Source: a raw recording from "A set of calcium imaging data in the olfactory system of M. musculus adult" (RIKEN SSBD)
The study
The authors use in vivo two-photon calcium imaging (Olympus FV1000) at several levels of the adult mouse olfactory system, from sensory neurons to mitral/tufted cells, and compare activity during nasal airflow and during odors.

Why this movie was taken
It is one of a series of repeated trials at different airflow rates (files for 50, 100 and 300, probably mL/min) in the same named field; this is rate 100, field posterior1, trial 1. GCaMP (variant not recorded) is imaged in olfactory sensory neuron axon terminals in olfactory bulb glomeruli. Both panels show the same 509 x 509 µm field, 1.99 µm per pixel. Left: fluorescence in gray, fixed contrast. Right: dF/F against the mean of 0-9 s; black no change, red +12%, yellow +32%, white +60% or more, blue -10%, cyan -20%. 104 frames, 0.429 s apart, 0.0 to 44.2 s, as a 3-frame running mean. Airflow times are not recorded; onset near 13 s is only inferred from other sampled trials, and the end is unknown. No breathing trace, motion correction or bleaching correction; single sniffs cannot be resolved, and fast flicker or banding may be aliasing.

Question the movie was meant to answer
Does glomerular calcium signal change with nasal airflow at this rate, and if so where and when?

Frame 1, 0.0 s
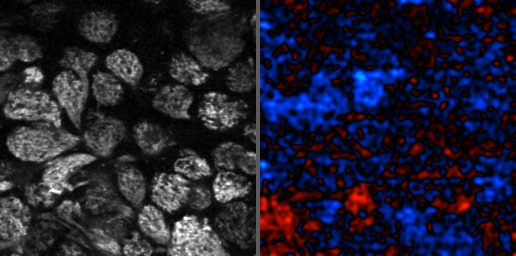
The field is a sheet of olfactory bulb glomeruli, each a knot of neuropil where sensory axons release glutamate onto mitral, tufted and periglomerular cells. In the mouse, axons from neurons expressing the same odorant receptor generally converge on the same glomerulus, so each unit reports roughly one receptor type. GCaMP fills the axon terminals, giving the round to teardrop-shaped units their grainy texture. The dark gaps between them probably hold unlabelled juxtaglomerular cells and vessels, and the streaks sweeping between some units are probably incoming axon bundles. Resting brightness mixes indicator level, depth and calcium, so a bright glomerulus is not necessarily an active one.

When sensory neurons fire, calcium enters their terminals and GCaMP brightens. Other work shows that many of these neurons also respond to mechanical pressure, largely through the odor-transduction cAMP cascade; the trial asks whether airflow drives such input here.

The terminals are near rest, before the inferred airflow onset, but not level. A dim patch of neuropil among the axon streaks and the lower left edge glomerulus sit 6-9% above their 0-9 s means. Several others sit 4-9% below: the teardrop, the round glomerulus beside it, the broad one to its left, the oval one and the large bright one at the lower border. Opposite offsets that respect glomerular outlines suggest real differences in receptor-specific input, perhaps linked to breathing. The horizontal banding may be partly sampling of breathing during the scan, so one frame cannot settle this.

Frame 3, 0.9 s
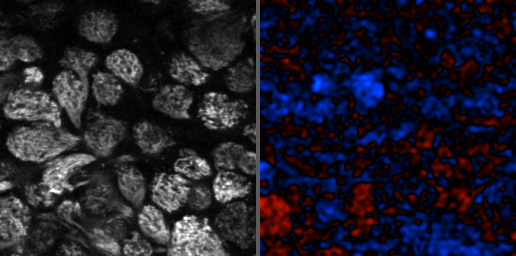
The sensory terminals stay near rest, with no field-wide calcium rise before the inferred airflow onset, while their starting offsets shrink. The dim neuropil patch among the axon streaks halves its excess, from about 9% to 4%, and the lower left edge glomerulus eases only slightly, to about 5%. The round glomerulus beside the teardrop, the lowest of the group, moves from about 9% to 7% below its 0-9 s mean. The running mean shares raw frames across this interval, so some of the persistence is built in.

The broad low band fades, but what fades is mainly the deficit of two glomeruli, the teardrop and the broad one to its left, while the round one keeps a decrease that fits its outline. That favours local differences in terminal calcium over a scan artefact alone. High and low groups are drawing toward rest together, as if the terminals were settling after something that had raised some receptor-specific inputs and lowered others, perhaps a breath. Small focus shifts could also contribute.

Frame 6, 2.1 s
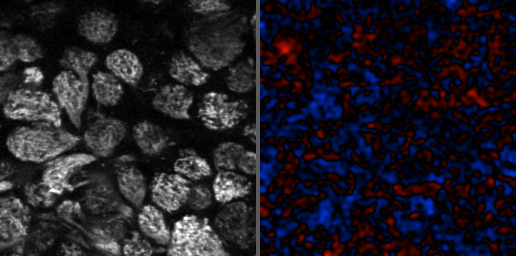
The sensory terminals are settling toward rest, raised and lowered groups alike. The dim neuropil among the axon streaks and the lower left edge glomerulus have lost their rises, and the round glomerulus beside the teardrop has climbed to about 2% below its mean. The broad glomerulus left of the teardrop has recovered from 7% to about 1% below. The end points share no raw frames, so averaging does not explain the change.

Opposite-signed offsets that shrink together over about two seconds look less like random firing in each glomerulus than like the tail of one earlier event. Probably a strong breath, or a stimulus before recording began, drove some receptor-specific axon groups and lowered input to others, and terminal calcium is now returning as channel entry and extrusion rebalance. Recovery in opposite directions argues against a uniform brightness change, though tissue movement could still contribute.

One glomerulus near the upper left edge behaves differently and rises locally by roughly 5-8%, while the teardrop and a small axon-rich unit stay slightly low. With no coordinated rise, this remains the noise floor any airflow response must exceed.

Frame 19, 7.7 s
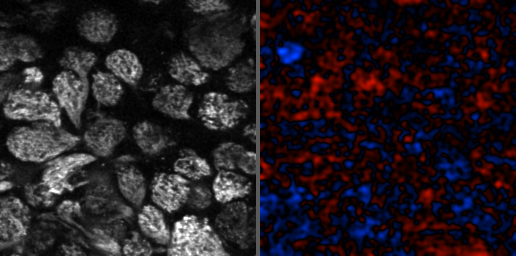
Individual glomeruli are drifting on their own over several seconds, while the field still shows no common calcium rise before the inferred airflow onset. The glomerulus near the upper left edge holds its rise until about 4 s, passes through its mean, and sits roughly 10% below it by 7 to 8 s. Meanwhile the teardrop and its round neighbour climb modestly above theirs. The round unit has thus moved from about 9% below to 4% above its mean over nearly 8 s.

Because the reference mean spans 0-9 s, an early high is partly bound to look like a later low, and units that began low must end a little high; the upper left swing itself is local. Opposite directions argue against bleaching; a small focus shift remains possible, though the outlines hold steady. Probably receptor-specific spontaneous firing, or periglomerular inhibition of terminal calcium entry, is changing. Banding through some of the raised areas makes their exact extent uncertain.

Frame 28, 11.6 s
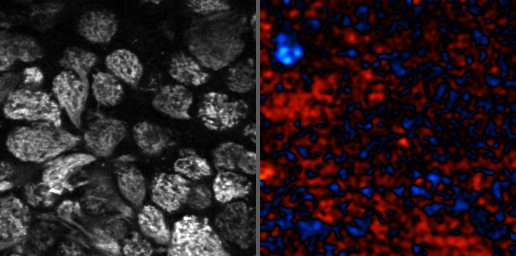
Receptor-specific terminal groups keep drifting apart before the inferred airflow onset. In the glomerulus near the upper left edge, the decrease deepens from roughly 10% at 7.7 s to 15-20% in places by 11.6 s, within nearly the same outline. Meanwhile the broad glomerulus left of the teardrop rises by about 9 s and stays near +10%, and a small dim unit at the left edge climbs to roughly +15%. The large bright glomerulus at the lower border rises weakly.

These times lie past the 0-9 s reference, so the deepening fall is not merely the counterpart of an early high. If it reflects calcium, those terminals had ongoing calcium entry to lose: probably tonic firing that slackened, or stronger presynaptic GABA or dopamine inhibition. Bleaching cannot explain the rises, though slow tissue movement in depth could produce mixed signs. The baseline is therefore not flat, and a later airflow response must be separated from trends already under way.

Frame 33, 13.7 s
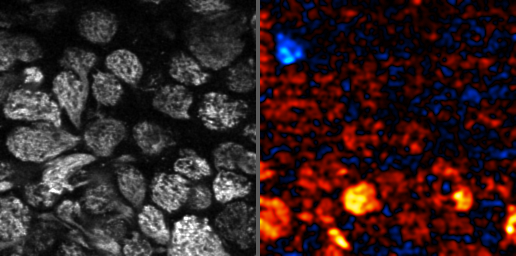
A selected set of sensory axon groups has switched on together, the first synchronized calcium rise in this trial. Nothing stood out at 12.9 s. By 13.3 s terminals in the dim neuropil among the axon streaks, a narrow axon-rich strip below it and a unit at the lower right edge rose weakly, and by 13.7 s the dim neuropil reaches roughly 40%. The lower left edge glomerulus and a small dim unit beside a brighter one join in, while most glomeruli stay near rest.

This timing fits the inferred airflow onset. Probably, flow opened the transduction cascade in neurons with particular receptors, and their spikes drove calcium entry at the terminals. Trace odor in the air could do the same. The running mean blurs the exact onset, and low resting fluorescence inflates dF/F in dim units.

The upper left glomerulus stays low, so its earlier decline appears independent of this response. Sharp, glomerulus-bounded rises with steady outlines argue against movement.

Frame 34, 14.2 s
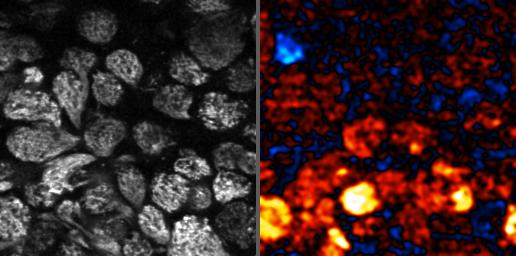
The responding sensory terminals are still loading calcium, and more axon groups are joining at lower amplitude. The dim neuropil among the axon streaks climbs from roughly 40% to 60% or more in its core within one frame step. The lower left edge glomerulus and the small dim unit beside a brighter one also strengthen, so calcium entry still outpaces extrusion. Successive running means share raw frames, so the underlying rise may be steeper than it appears.

The round glomerulus just above the streaks now rises by about 10-20%, mostly around its rim, and its neighbour has a small hot spot at its lower edge. Terminals within one glomerulus may be unevenly recruited, or the optical section may cut terminal-rich and terminal-poor compartments.

Most glomeruli in the upper half stay near rest and the upper left one remains low. This graded, regional pattern probably reflects differing sensitivity of receptor-specific neurons to flow or trace odor, although scattered light may add to the weak haze around strong responders.

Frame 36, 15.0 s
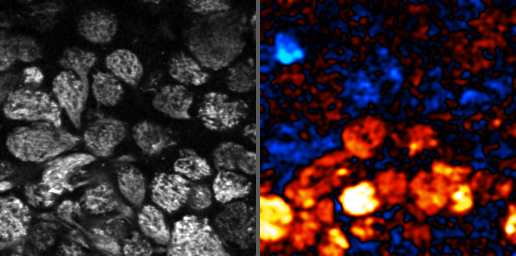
The response reaches its peak and sorts into distinct levels: the slower axon groups are still loading calcium, the strongest have stopped climbing, and some glomeruli fall below rest. The dim neuropil among the axon streaks is at the 60% ceiling across most of its area, and the lower left edge glomerulus levels off at about 40%. The round glomerulus above the streaks fills in beyond its rim to about 12% averaged over its outline, and the larger lower right unit strengthens to about 17%. The narrow axon-rich strip, briefly as strong as the lower left glomerulus, has already slipped from about 42% to 33%, and the lower right edge unit has turned down too, so their calcium entry is probably slackening first.

The weaker rises now follow the outlines of individual glomeruli, so scattered light, which I raised at 14.2 s, explains less of them.

Meanwhile the tapered glomerulus left of the round responder and the round one beside the teardrop drop to about 5% below their means within 1.3 s of the first strong rise. Their ongoing input may have slackened, or GABA or dopamine from juxtaglomerular cells may be suppressing their terminals. Unlike the slow pre-onset drifts, these dips begin abruptly and together, just after the response starts, which makes a link to the response likely; the mechanism is a guess.

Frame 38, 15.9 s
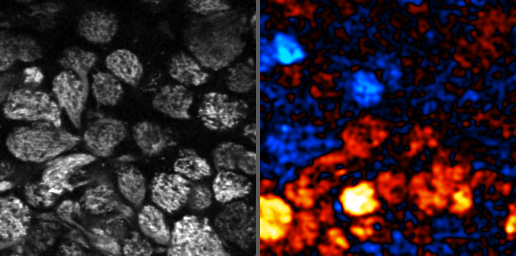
The response has passed its peak in all the main sensory axon groups. The round glomerulus above the axon streaks slips from about 12% to 8%, most clearly in its lower part, and its neighbour, the lower right cluster and the lower left edge glomerulus also ease. The core of the dim neuropil still touches the 60% ceiling, which hides its change in dF/F, but its fluorescence shows that it has already lost about a fifth of its rise. Extrusion is probably overtaking calcium entry as the neurons adapt or presynaptic inhibition builds; weakening flow is possible, since its end is unknown. Because the round unit fades beside a still-strong responder, its rise was not mainly scattered light.

Meanwhile the glomerulus beside the teardrop falls to about 12% below its mean, across nearly its whole outline, and the tapered one reaches about 6%. A unit at the upper left edge swings from about 8% above to 9% below its mean in 2 s. In repeated trials of this field the same glomeruli fall just after onset from flat baselines, so these are response-locked decreases, not drift. Their terminals must have had tonic calcium entry to lose. It could fall because their own neurons fire less during airflow, or through GABA-B or D2 dopamine receptors on the terminals (D2 action: PMC7304284). Imaging papers describe GABA-B control as largely confined within a glomerulus (PMC7335155), which weakens suppression by active neighbours.

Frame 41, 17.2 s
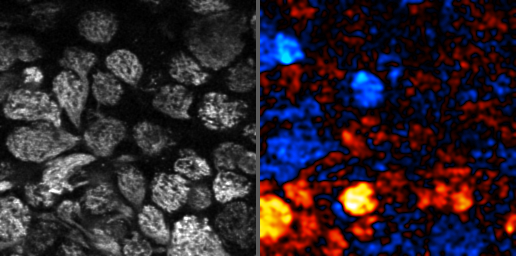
The sensory axon groups are now losing calcium at different relative rates. Over 1.3 s the round glomerulus above the axon streaks loses about half its rise and breaks into remnants along its left and upper rim, its neighbour falls close to rest, and the lower right cluster and narrow axon-rich strip lose around 40%. The dim neuropil drops below the 60% ceiling but averages about 40%, losing only a fifth of its rise, and the lower left edge glomerulus eases from about 36% to 30%. If calcium entry had simply stopped everywhere, indicator decay should give roughly similar fractional losses. The strongest groups are therefore probably still firing, through more sensitive or slowly adapting neurons, although local buffering or indicator saturation could prolong their signal.

The large bright glomerulus at the lower border now slips about 5% below its mean and the tapered one stays low, whereas the glomerulus beside the teardrop stops falling. The thin dip beside the dim neuropil lies in the small axon-rich unit between the two strongest responders, which was slightly raised at onset and now falls below rest. Repeated trials show the same reversal, so lost terminal calcium explains it better than tissue shift.

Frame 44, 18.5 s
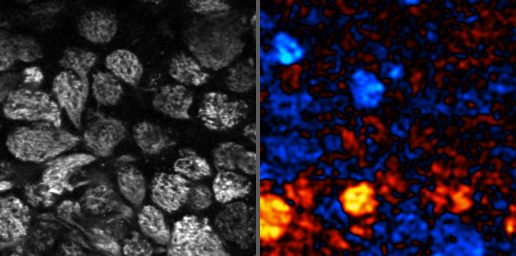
The strongest sensory axon groups are now losing calcium together, but slowly. The dim neuropil falls from about 40% to just over 30% and the lower left edge glomerulus eases from 30% to about 26%, step by step over 1.3 s. GCaMP signals commonly decay by half in about a second or less once entry stops, so these terminals are probably still firing at a declining rate as transduction adapts. The unrecorded variant, saturation or slow buffering could also stretch the fall. The small dim unit in the lower right cluster barely changes, while the rim remnants of the round glomerulus above the axon streaks persist.

The decreases are diverging. The tapered glomerulus climbs partway back toward its mean, whereas the broad one left of the teardrop has sunk to about 5% below and the large bright one falls a little further. The one beside the teardrop stays 10% or more below, and the oval glomerulus beside the large bright one reaches about 5% below. A single shared suppression would not easily produce opposite trends, so local changes in input or inhibition seem likelier.

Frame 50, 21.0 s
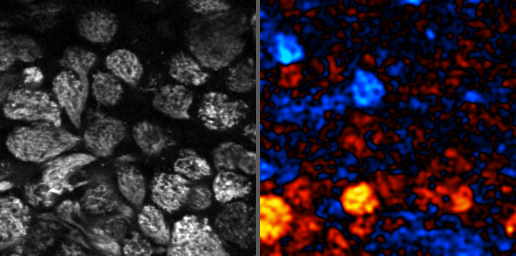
The strongest sensory axon groups have settled onto a plateau: for 2.5 s the dim neuropil among the axon streaks fluctuates around 25-30% and the lower left edge glomerulus stays near 26%. The shared decline I described at 18.5 s has thus nearly stopped. Had calcium entry ended, a typical GCaMP would have lost most of this signal, so entry probably now balances extrusion, with partly adapted neurons still firing. That suggests the airflow or trace odor persists, although slow calcium buffering remains possible. The small dim unit in the lower right cluster also holds, near 13-17%, as do the narrow axon-rich strip and the lower right edge unit at about 10%. The round glomerulus above the streaks and its neighbour are close to rest, so receptor types differ in how long they sustain their input.

The tapered glomerulus returns almost to its mean by about 20.6 s, while the broad one left of the teardrop stays about 4% low, the one beside the teardrop 10-15% low and the upper left unit nearly 20% low in its core. This unequal recovery again points to local control. The small bright unit next to the upper left one climbs gradually to about 7-10%; such a late rise, within the range of pre-onset drifts, is probably independent of the response.

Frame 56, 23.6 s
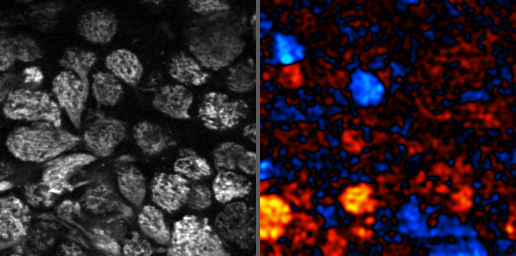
The strongest sensory axon groups are still holding calcium above rest. The lower left edge glomerulus stays near 25%, and the dim neuropil among the axon streaks slips from about 31% to 24% over 2.6 s, a level it had already touched near 20 s. At most this is a very slow decline. Probably its neurons keep firing while adapting a little further, though slow buffering could also stretch the fall.

The oval glomerulus beside the large bright one has lost the most calcium signal in this interval, reaching about 7% below its mean and 10% in places, and its large neighbour also stays low. The decrease follows the oval's outline, so it is not just banding. It is the end of a steady fall from about 4% above its mean at 15 s, through rest near 16.5 s, to 5% below by 18.5 s, rather than a late event. A fall that starts within two seconds of the response and then persists fits a response-linked loss of tonic input or maintained presynaptic inhibition better than local focus drift. The unit beside the teardrop and the upper left one barely change.

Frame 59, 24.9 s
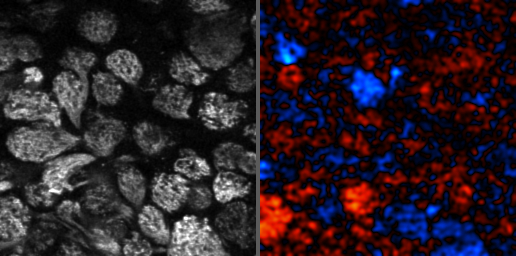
The strongest sensory axon groups are now losing calcium together, and the slow plateau is ending. Within 1.3 s the lower left edge glomerulus and the dim neuropil among the axon streaks both fall from about 24% to 13-14%, step by step across their whole areas. The weaker responder on the right also fades toward the noise. Having barely declined for several seconds, these terminals now lose nearly half their signal at a pace compatible with indicator decay after calcium entry drops sharply. Probably the airflow or trace odor has stopped or weakened, about 10 s after the response began. Its true end is not recorded, but repeated trials of this field at this rate fall steepest at nearly the same time, which fits a timed flow better than a chance lull in breathing.

The low glomeruli do not deepen in step, which argues against uniform dimming. The unit beside the teardrop stays about 10% low, and the oval and upper left ones have eased by 2-3%. If active neighbours were suppressing them, recovery should follow; it is only just perceptible.

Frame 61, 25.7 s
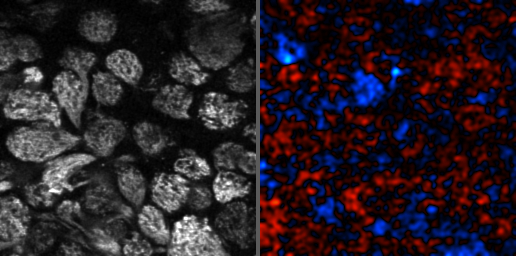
The last strong sensory axon groups are nearly back to rest, which fits calcium entry having largely stopped. Within 0.9 s the dim neuropil falls from about 13% to 5%, surviving mainly as a strip along its left side, and the lower left edge glomerulus drops to a similar, patchy level. Losing half or more in under a second matches typical GCaMP decay, so extrusion now probably meets little new entry, and slow buffering explains less of the earlier plateau. Stopped or weakened flow would look like this.

The low glomeruli are recovering too, more slowly. The unit beside the teardrop eases from about 12% below its mean at 24 s to 8%, the oval one from 7% to 3%, the large bright one from 5% to 3%, and the upper left unit from 13% to 8%. A small axon-rich unit between the responders has not yet followed. Because several decreases lift as the responders switch off, they probably depend on the same airflow. Restored tonic firing in their own neurons or release from presynaptic inhibition would both do this, and the lag behind the responders fits a slower process.

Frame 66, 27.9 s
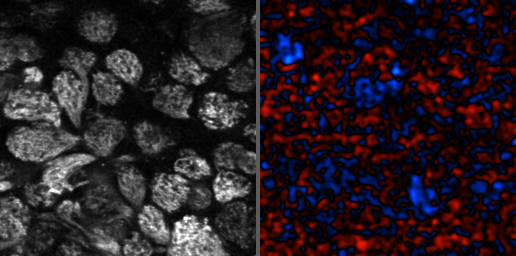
The responding sensory terminals have returned to rest: the dim neuropil among the axon streaks loses its last strip by about 27 s, and the lower left edge glomerulus fades into the noise. With no residual signal, calcium has probably been pumped out and evoked firing has ended. The whole fall from the late plateau took about 3 s, so a long-lived buffering tail now seems unlikely.

The low glomeruli keep recovering at different speeds. The oval one and its large bright neighbour return to their means, and the small axon-rich unit between the responders also recovers. The unit beside the teardrop is patchily about 4% low, and the upper left one has climbed to about 6% low, its highest level since 7-8 s, though its core is still near 10% low. Its slow pre-onset decline was therefore interrupted by a rise after the responders switched off. Most of these units now sit near where they were before the response, which fits an airflow-linked loss of tonic calcium entry that reverses when flow ends.

A new dip of about 10% appears from 27.5 s along one side of the glomerulus above the oval one. Because it covers only an edge, slight tissue shift is as likely as lost calcium.

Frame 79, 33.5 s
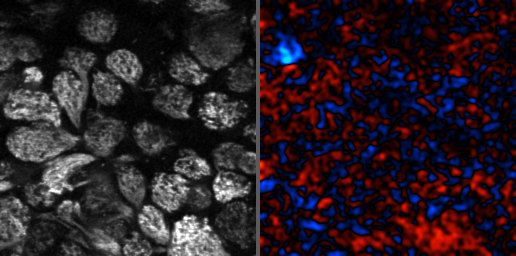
The sensory terminals that responded stay at rest, so evoked firing does not resume, and the depressed glomeruli complete their return. The unit beside the teardrop comes back close to its mean by about 29.6 s, and the edge dip above the oval glomerulus fades too. The upper left glomerulus instead sinks again, from about 6% to 10% below its mean and 15% in its core. That second fall begins after the responders are silent, so lingering suppression by them is an unlikely cause; slackening tonic input or focus drift fits better.

The large bright glomerulus at the lower border rises from about 2% at 28-30 s to 5%, and the broad one left of the teardrop to about 3%. Both stood 5-7% above their 0-9 s means just before the response and dipped during it, so they are returning to their pre-response level rather than overshooting. Repeated trials show the same dips, which makes drift an insufficient explanation. Temporary presynaptic inhibition or reduced input to their own neurons during flow remain the candidates.

Part of the bright axon-rich unit rises to about 10-15% near 29.6 s and eases by 33.5 s, probably from brief spontaneous firing. A small rise at one edge of a lower right glomerulus may be tissue shift.

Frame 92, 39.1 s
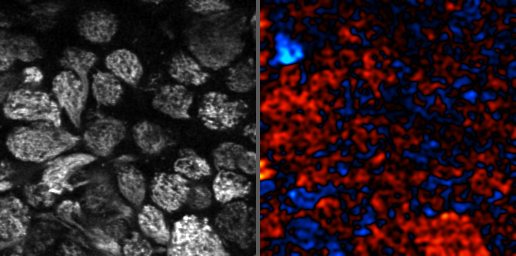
The former responders stay near rest, so evoked firing has not resumed, while other receptor-specific terminal groups drift slowly upward. The broad glomerulus left of the teardrop climbs to about 6-7%, clearest within its outline from 37 s, which regains its pre-response level, and its tapered neighbour below rises more weakly. The large bright glomerulus at the lower border reaches about 7% and fills its outline more evenly. Probably their tonic firing has recovered or presynaptic inhibition has eased. Gains spread over seconds, unlike the abrupt onset at 13.3-13.7 s, argue against a second airflow response.

The small dim unit at the left edge averages about 12% by 36 s and again by 39 s, close to its level before the response, with brighter spots at the border of the field. An adjacent patch falls about 5%, so slight tissue shift could exaggerate its rise. The upper left glomerulus remains 15-20% low in its core, and two axon-rich patches at the lower left dip about 5%. These mixed signs rule out bleaching as the sole cause; slow focus drift remains possible.

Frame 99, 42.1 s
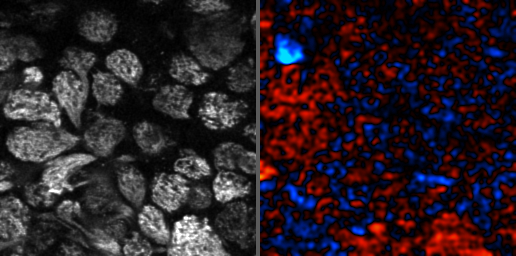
The responding sensory terminals stay at rest, with no second evoked calcium rise about 15 s after the first one ended. Only slow, glomerulus-specific change continues. The upper left glomerulus falls a little further, to about 20% below its mean over most of its outline. This fall resembles its decline before onset and proceeds without any evoked activity, so slackening tonic input or local focus drift explains it better than suppression by responders, even though it deepened and then eased around the response.

The broad glomerulus left of the teardrop and the large bright one at the lower border stay roughly 7-9% above their means. The small dim unit at the left edge averages about 15% until 41 s, then eases to about 11%.

The faint rise across the central glomeruli fades over 1-2 s without following individual outlines. That suggests a shared fluctuation or scan banding rather than receptor-specific firing. A narrow dip between two lower right glomeruli follows their border, so slight tissue shift explains it better than terminal inhibition.

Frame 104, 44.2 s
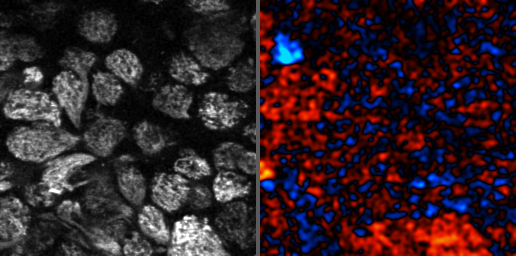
The former sensory-terminal responders stay near rest to the end of the recording, while the large bright glomerulus at the lower border gains more calcium signal. It climbs over about 2 s from roughly 7% to 11%, reaching 15-17% in places and filling its outline by 43.8 s. Probably its spontaneous firing is strengthening or presynaptic inhibition is easing. However, the rise also spreads sideways across neighbouring units, and a dip appears just above its upper border, so scan banding or slight tissue shift may add to it.

The small dim unit at the left edge climbs to about 20%, and the upper left glomerulus stays about 20% low in its core.

Overall, this trial shows one selective response, from about 13.3 to 27 s, most sustained in two terminal groups, together with decreases in several other glomeruli that lift as it ends. Its timing fits airflow, but without flow times or an odor control it cannot separate mechanical from trace-odor drive.

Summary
Sensory neurons expressing the same odorant receptor generally send their axons to a common glomerulus. Spikes open calcium channels in the terminals there, so GCaMP brightens as they release glutamate onto bulb neurons. The terminals began slightly off rest, some raised and some lowered, and settled over a few seconds; until 12.9 s there was no common rise, only local drift. At 13.3-13.7 s a selected set, mostly in the lower half of the field, switched on together. The dim neuropil among the axon streaks reached the 60% ceiling by 14.6 s. The lower left edge glomerulus, a narrow axon-rich strip, the lower right edge unit and a small dim lower right unit each peaked near 40%. Most faded quickly, while the dim neuropil and lower left glomerulus held about 25% until 23.6 s, probably because partly adapted neurons kept firing. Meanwhile other glomeruli lost calcium: relative to their level just before onset, the one beside the teardrop fell about 16% and the broad left, oval and large bright ones about 10%. From about 24 s the responders fell together, reaching rest by about 27 s, and the decreases lifted more slowly. Afterwards only local drift remained: the large bright glomerulus rose late, and the upper left one ended about 20% low.

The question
Yes, with limits. Terminal calcium changes in a selective, time-locked way, and in both directions. The rise is absent at 12.9 s, weak at 13.3 s, obvious at 13.7 s, peaks at 14.2-15.0 s, persists at 18.5 and 23.6 s, and is nearly gone at 25.7 s. The dim neuropil responds most, four other units strongly, the larger lower right units and the round glomerulus above the streaks less (about 10-17%), and most upper glomeruli little or downward. Five repeats of this field (two at 100, two at 50, one at 300) show the same responders from 13.3-13.7 s and the same dipping glomeruli. The fall comes near 24 s at 100 and 300. The dim neuropil averages about 12-26% late in the response (20-24 s) at 100, is below rest at 50, and stays at the ceiling at 300, so persistence grows with rate. This makes airflow the likely cause. Flow times are unrecorded, only these trials were compared, and none separates pressure from trace odor.

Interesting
1. The starting offsets resemble a faint copy of the later response: glomeruli raised at 0.0 s were mostly those that later rose, and lowered ones those that later dipped (correlation about 0.8 across 32 regions). They faded within a few seconds, and the repeats lack them. Probably a strong breath or earlier flow had just ended. Moderate confidence. Test: record breathing and flow, and vary the gap between trials.

2. Responders differed in persistence: the round glomerulus lost most of its rise in about 3 s, while the strongest two lasted over 10 s. Receptor types may differ in sensitivity or adaptation; airflow-evoked amplitudes also vary between glomeruli in earlier work (reviewed in PMC13116878). High confidence in the difference, low in its cause. Test: flow steps of varied length and rate, with and without filtered air and cAMP-pathway blockade.

3. The dips are reproducible and not mere drift. At rate 50 they persist at 20-24 s although the excited glomeruli in this field are back at or below rest, so feedback from these neighbours cannot fully explain them. GABA-B control of these terminals is described as largely within a glomerulus (PMC7335155), so reduced firing of their own neurons during flow is an attractive alternative; D2 dopamine inhibition (PMC7304284) or active glomeruli outside the field remain possible. Flow-linked movement in depth is not excluded. High confidence in the dips, low in mechanism. Test: image the sensory cell bodies, track depth, and block GABA-B and D2 receptors.

